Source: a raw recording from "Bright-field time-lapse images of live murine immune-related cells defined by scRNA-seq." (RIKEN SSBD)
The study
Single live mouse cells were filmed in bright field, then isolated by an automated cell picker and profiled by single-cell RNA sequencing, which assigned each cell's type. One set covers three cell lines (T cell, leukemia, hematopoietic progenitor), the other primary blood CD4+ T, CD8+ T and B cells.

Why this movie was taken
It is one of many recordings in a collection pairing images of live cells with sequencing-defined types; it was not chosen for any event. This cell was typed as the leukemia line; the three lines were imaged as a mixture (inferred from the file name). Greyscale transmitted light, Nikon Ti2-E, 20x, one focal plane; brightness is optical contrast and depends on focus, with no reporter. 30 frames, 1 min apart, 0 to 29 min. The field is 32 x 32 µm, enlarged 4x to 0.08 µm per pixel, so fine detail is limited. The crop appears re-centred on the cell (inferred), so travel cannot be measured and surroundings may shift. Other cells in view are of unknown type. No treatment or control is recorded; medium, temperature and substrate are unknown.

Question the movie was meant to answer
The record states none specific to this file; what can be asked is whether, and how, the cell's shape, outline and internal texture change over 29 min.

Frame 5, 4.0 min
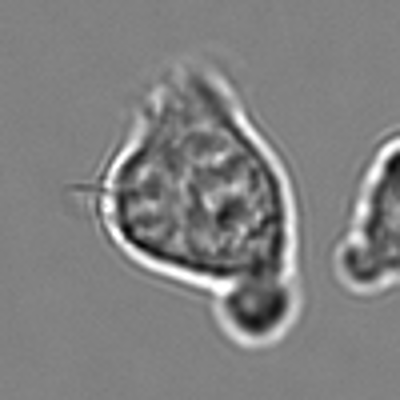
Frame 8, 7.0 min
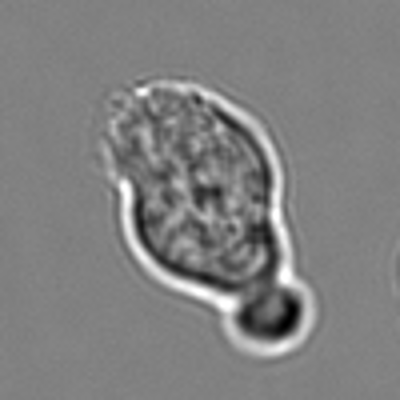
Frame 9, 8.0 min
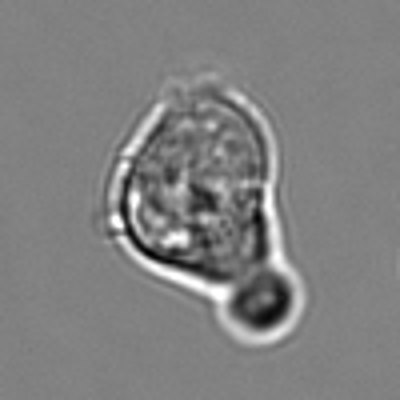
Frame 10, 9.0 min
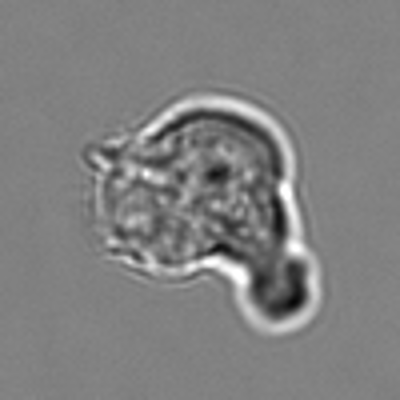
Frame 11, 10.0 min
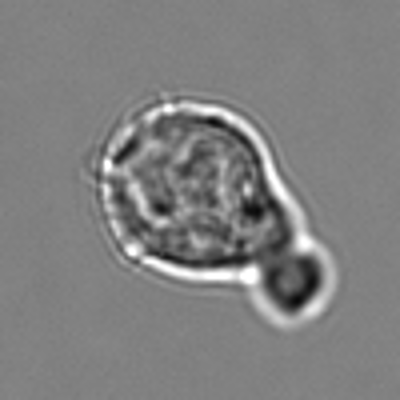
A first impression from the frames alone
Leftover spikes and beads on a collapsed edge seem to predict where the next front forms. Seen: hair spikes on one flank at 4 min are followed by ruffles there at 5 min. Spikes on the neighbouring edge at 5 min are followed by ruffles reaching that edge at 6 min. Flank spikes at 8 min precede the side front at 9 min, the beaded rim at 10 min precedes ruffles at 11 min, and spikes at 12 and 16 min precede fronts at 13 and 17 min. Beads at 21 and 22 min precede projections at those corners one minute later, and the spike at 25 min is followed by a folded knob at 26 min. The notes treat these cases singly. Together they suggest that front switching is not random and that an abandoned site keeps a short-lived actin or adhesion memory. There are misses: the small mid-edge spike at 24 min gave no front, and the beads at 21 min arose on a previously smooth corner. The memory mechanism is inference; the sequence is visible but was selected after the fact.

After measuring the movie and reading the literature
Edge spikes do not foretell the next front
In one crawling mouse leukemia cell the edge pushed out within a minute near 17 of 24 hair-like spikes or bright beads, but it did so just as often (about 72%) at the same positions at other times, so the spikes gave no detectable forecast.

This leukemia cell crawls with a dark rear knob and a broad front that ruffles, collapses and swings from side to side. The first reader noticed hair spikes and bright beads on the front edge and suggested that they mark where the next front will rise, as if a collapsed site kept a short memory.

The spikes and beads are real in this one cell. They are visible at the named times, and a roughness measure ranks the marked sites well above the rest of the front. The prediction is what fails. I marked 24 sites, 16 of them the reader's, though not blind to the outcome. Within 20 degrees of a site the edge advanced in the next minute in 17 of 24 cases, which sounds impressive; the same positions in other frames did so 72% of the time. The reader's sites scored 12 of 16 against 70%. At the exact site only 5 of 24 advanced and nine retracted. Renewed ruffling gave no significant excess.

The test the claim most needs compares rough and smooth edge that has just retracted, at equal distance from the previous front and with edge shape controlled. It gave 0.092 with an interval of -0.113 to 0.290 here, and intervals including zero in all five other movies, three of them leukemia cells.

Some results lean the other way. Before shape was controlled, rough just-retracted edge advanced more often in two other leukemia cells, and the main cell's estimate was positive. One T-cell-line movie keeps a small positive link on its whole edge. Marked sites were slightly rougher the minute before, so some had indeed just ruffled. Roughness lingers faintly for one minute. Power also matters: a rule obeyed in three quarters of frames would be found 94% of the time, one obeyed in half only 57%. A strong rule is excluded; a weak bias is not.

The simplest account, an inference, is selection after the fact: on a front this busy, almost any spike has a plausible successor nearby. What the spikes are, and any actin or adhesion mechanism, is untested. The re-centred crop hides position on the dish, so a substrate-fixed effect remains possible, although three alignments agree.

Positional memory of pseudopods is established elsewhere: about 20 s in Dictyostelium, with evidence in neutrophils, modelled as a locally excitable cortex; HL-60 fronts instead show local inhibition. Spikes as the marker would have been the new part, and that part failed. The record reports nothing on this, and no source paper was found.

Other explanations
1. Faint one-minute persistence of the same ruffling zone (about 50%, can coexist): FOR roughness lag-1 0.16 vs 0.05 at lag 2; marked sites already rougher the minute before, p=0.043. AGAINST not significantly rougher the minute after (p=0.14-0.16). Needs no memory at an abandoned site.
2. Edge-shape confound (likely source of the raw correlations in other movies): FOR roughness correlates with local fill 0.35-0.53 and the link to advance largely disappears after control. AGAINST other5 keeps a small residue. The score is itself partly inflated at curved halo, so control may also remove some true signal.
3. True local actin/adhesion memory marked by spikes (about 6%): FOR positional pseudopod memory exists in other cells; uncontrolled estimates positive. AGAINST controlled test 0.092 [-0.113, 0.290] and hand counts at null; published memory of about 20 s is shorter than one frame.
4. Registration error hiding a real effect (about 10%): the crop is re-centred and no substrate landmark exists. AGAINST crop, body and knob alignments and 20-30 degree tolerance agree. Cannot be closed with this recording.

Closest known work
PMC7877599 (opened, passages), nearest: Dictyostelium, neutrophils, mesenchymal stem cells and a chytrid; short-term memory, about 20 s in Dictyostelium, enhances one new pseudopod at the previous pseudopod's position, attributed to SCAR/WAVE; a longer polarity memory of about 2 min. Same: positional memory of fronts. Differs: the marker is the earlier pseudopod, not spikes or beads; seconds, not minutes; other cells. What would have been new is spikes as the predictor; that part failed here, so nothing new is left.
PMC3310873 (opened, passages): excitable cortex and memory model; active pseudopods leave locally more excitable cortex. Same idea as the reader's mechanism; no spikes.
PMC10553818 (opened, passages): HL-60 fronts show local negative feedback on Rac, the opposite sign.
PMC2668753 (abstract only): ordered, non-random pseudopod placement in Dictyostelium.
PMC4167701 (abstract only): filopodia adhesions mature with local lamellipodial advance/retraction cycles in fibroblasts; its abstract does not test prediction of a new front.

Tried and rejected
Tests that could not be run: blind marking (I had seen the outcomes), a substrate-fixed frame, faster sampling, and any actin/Rac reporter.
Excerpting: the depositors' re-centred 32 um crop and one-minute sampling could shift a site or miss fast fronts; three alignments and wide windows gave the same answer, but a substrate-fixed effect is not excluded. No near-duplicate frames; record states no averaging or dropped frames. 4x enlargement from 0.32 um pixels limits hair detail; spikes are seen in several frames, so enlargement alone did not make them.
First roughness band lay outside the halo and missed spikes; moved inward and rechecked visually. Partial correlation without concavity control was apparently positive in other2, other5 and other6, and raw rough-over-smooth excess in other2 and other3; not accepted because geometry control removed or nearly removed them. Main frames 1-2 excluded (neighbour merges). Rear knob hand-corrected in main frames 15, 17, 27; unreliable in other3, so whole edge used there.

